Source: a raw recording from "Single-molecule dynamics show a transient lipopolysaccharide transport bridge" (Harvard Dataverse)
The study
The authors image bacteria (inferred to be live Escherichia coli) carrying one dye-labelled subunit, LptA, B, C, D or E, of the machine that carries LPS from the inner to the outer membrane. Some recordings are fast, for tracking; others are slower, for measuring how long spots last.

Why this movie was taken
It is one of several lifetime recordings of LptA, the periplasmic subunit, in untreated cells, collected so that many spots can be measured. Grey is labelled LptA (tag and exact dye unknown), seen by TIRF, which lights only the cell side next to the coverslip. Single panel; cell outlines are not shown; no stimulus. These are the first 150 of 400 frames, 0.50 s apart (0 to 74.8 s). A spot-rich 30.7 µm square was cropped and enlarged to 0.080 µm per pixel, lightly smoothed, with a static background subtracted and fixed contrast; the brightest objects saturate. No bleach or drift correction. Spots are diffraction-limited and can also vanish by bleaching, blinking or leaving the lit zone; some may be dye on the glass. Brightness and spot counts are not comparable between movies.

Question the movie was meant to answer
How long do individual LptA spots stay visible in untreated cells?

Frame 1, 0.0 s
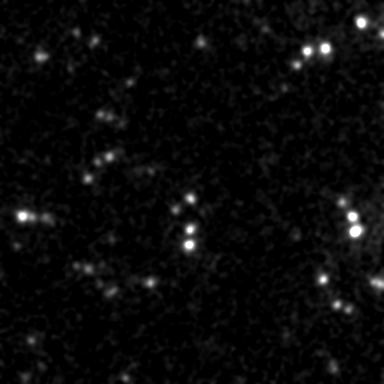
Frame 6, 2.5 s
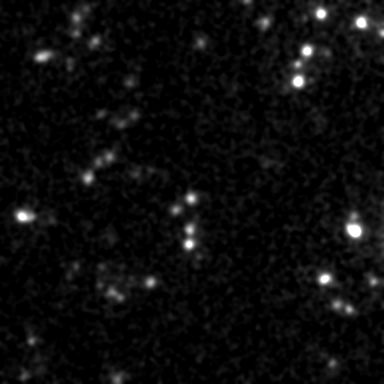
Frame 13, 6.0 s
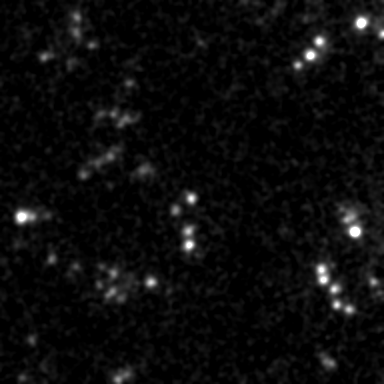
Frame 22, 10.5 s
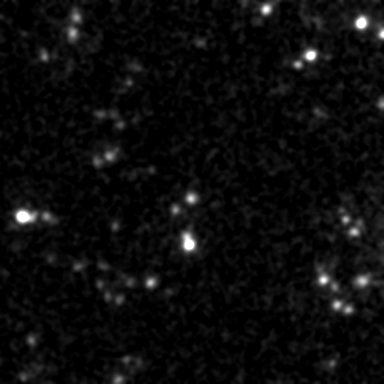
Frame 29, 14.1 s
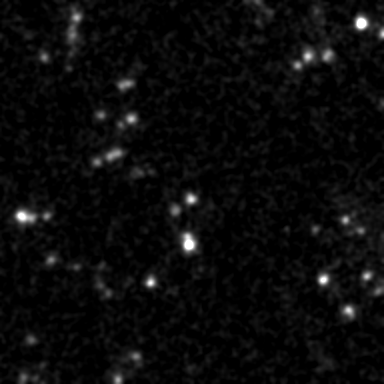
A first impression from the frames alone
Clustering LptA in the right-edge cell keeps returning to one home position near one end of the row, with one or two secondary positions. Frames: this cell was described as gathering and dispersing, but by eye bright LptA repeatedly reforms at about the same place at one end of its row. It is there at 0-6, 8.5-12.6, 36.1, 57.2-57.7, 64.8-65.8 and 70.3 s, agreeing within roughly 0.1-0.2 µm. Visits at 29.6, 42.7, 50.7 and 59.7 s fall within about 0.4 µm. A far position near the other end is used at 34.1, 50.7 and 64.8 s, and a middle one at 48.7-53.2 s. Inference: LptA may be recaptured at lasting docking places such as LptD/LptE clusters or a pole, which a freely wandering cluster would not predict. Main rival: a tilted rod whose pole is the best-lit contact point, so any LptA passing there looks bright. Repeat visits inside a short rod also need a chance model.

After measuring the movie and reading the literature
LptA revisits a cell end, no fixed point
In one bacterium, spots of the transport protein LptA keep reappearing around one rounded end, but after an early bright dwell only 2 of 46 later appearances there fall close to the supposed home point; whether the cell has other lasting docking sites remains open.

What could not be tested comes first. Docking needs an LptD or envelope channel, and the full 400 frames; neither is available. The source paper could not be opened. One test, whole-cell recurrence from Gaussian fits, came out against my reading.

LptA links the inner- and outer-membrane parts of the LPS transporter. Recapture at fixed partners should bring its spots back to one place. In the one cell concerned, spots trace the outline of a rod about 2.9 by 0.65 µm, and the proposed home is its rounded lower end. Bright spots do keep appearing there. From 0 to about 13.6 s this is one occupied spell, saturated at first, not several visits. Later listed visits lie 0.10-0.20 µm away, and four lie 0.37-0.47 µm away at the opposite corner. After 14 s, 2 of 46 tracks in the end zone, and 0 of 24 lasting two frames or more, fall within 0.12 µm of home; positions on the cap do not differ from even. At 0.20 µm a mild excess remains, 6 against 2.5 (p 0.036). So the end is reused, but a single home point is not supported.

Whether this cell has several lasting sites is open. Gaussian fits give 30 repeat pairs, about twice chance, and 0 of 21 simulations without sites reach that ratio. Peak detection shows no clear excess in the same cell (8 against 5.3 or 7.2), and neither does resampling all localisations. The simulations omit blinking and slow local wandering, which could also produce repeats.

In other movies, 3 of 3 LptA replicates show repeat dwells above chance and LptB does not. The excess disappears after spots occupied over 30% of frames are removed. That points to persistent molecules or stuck dye, but the cut would also remove real sites.

Could processing make the effect? Projection can: walls and cap collapse into a small zone. Saturation hides structure in the first 6 s, the smoothed images merge neighbours, and the 150-frame excerpt limits counts. Drift of about 0.07 µm is too small. Track brightness at ends is not higher than in bodies in most movies, which weakens the best-lit-end idea.

PMC11912417 and PMC11898776 place LptD in islands and all round the rim, so docking is plausible. Nothing here is established as new beyond that.

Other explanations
1) Lasting docking sites, about 18%. For: the Gaussian-fit excess above; middle flank used repeatedly; known LptD clusters. Against: no late home peak; not seen with peak detection. Even simulations with three sites used by 20% of events reached p below 0.05 (rim) in only 11 of 21 (Gaussian) and 7 of 21 (peaks), and never exceeded 1.95, so they do not reproduce 2.0 either.
2) The same molecules blinking, breaking as tracks or wandering slowly nearby, about 17%. For: it would give repeats without sites; pooled excess comes from persistently occupied spots. The simulation contained no blinking or slow wandering, so this is untested.
3) Best-lit end, about 3%. Against: median track amplitude end/body 31/35, 42/40, 35/46, 40/44, 43/46, and LptC 49/45. This cell's own tilt is untested.
4) Drift, under 2%: about 0.07 µm, smaller than the 0.4-0.5 µm separations and largely corrected.

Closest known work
Nearest opened: PMC11912417 (passages): LptD forms randomly distributed islands and outer-membrane proteins are immobile. Same: possible lasting docking places. Differs: no LptA, no revisit test. PMC11898776 (passages): LptD is all round the E. coli rim including poles, whereas new LPS enters along the cylinder and septum but not old poles. Same: Lpt part at poles. Differs: no LptA tracks. PMC5147803 (passages): FepA and TonB confined to about 0.18 and 0.27 µm, modelled with curved cell geometry; different proteins. PMC5852019 (abstract only): inner-membrane proteins follow outer-membrane islands when links form. PMC10842706 (source): not openable. Left as new: nothing established.

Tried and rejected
First fitting script gave no output. This cell's recurrence test was null by peak detection (12 versus 13.4, p 0.64) but strong by Gaussian fits; three nulls and three spot sets disagreed: Gaussian above 100 counts gave p 0.029-0.040 (rim), 0.04-0.10 (brief), 0.37-0.49 (all). End only: 0.022-0.064 (arc), 0.001-0.016 (brief) for the larger set. Simulation with and without sites run after the first submission; it does not match every real count (58 versus 45 dwells) and gave false positives in 3 of 21 (Gaussian, rim). Planted-site control: 8 visits found 97-99% of the time at 0.12 µm, 3-5 visits 7-38%. Arc kymograph of brightest pixel lacks drift correction, and saturation biases it before 14 s; replaced by a check. Dwells of 20 or more frames: ends 12/162, 1/137, 3/28, 4/98, 3/84; bodies 15/212, 9/179, 4/28, 5/156, 1/139, no consistent end preference. Missing: frames 151-400, outlines, LptD channel.

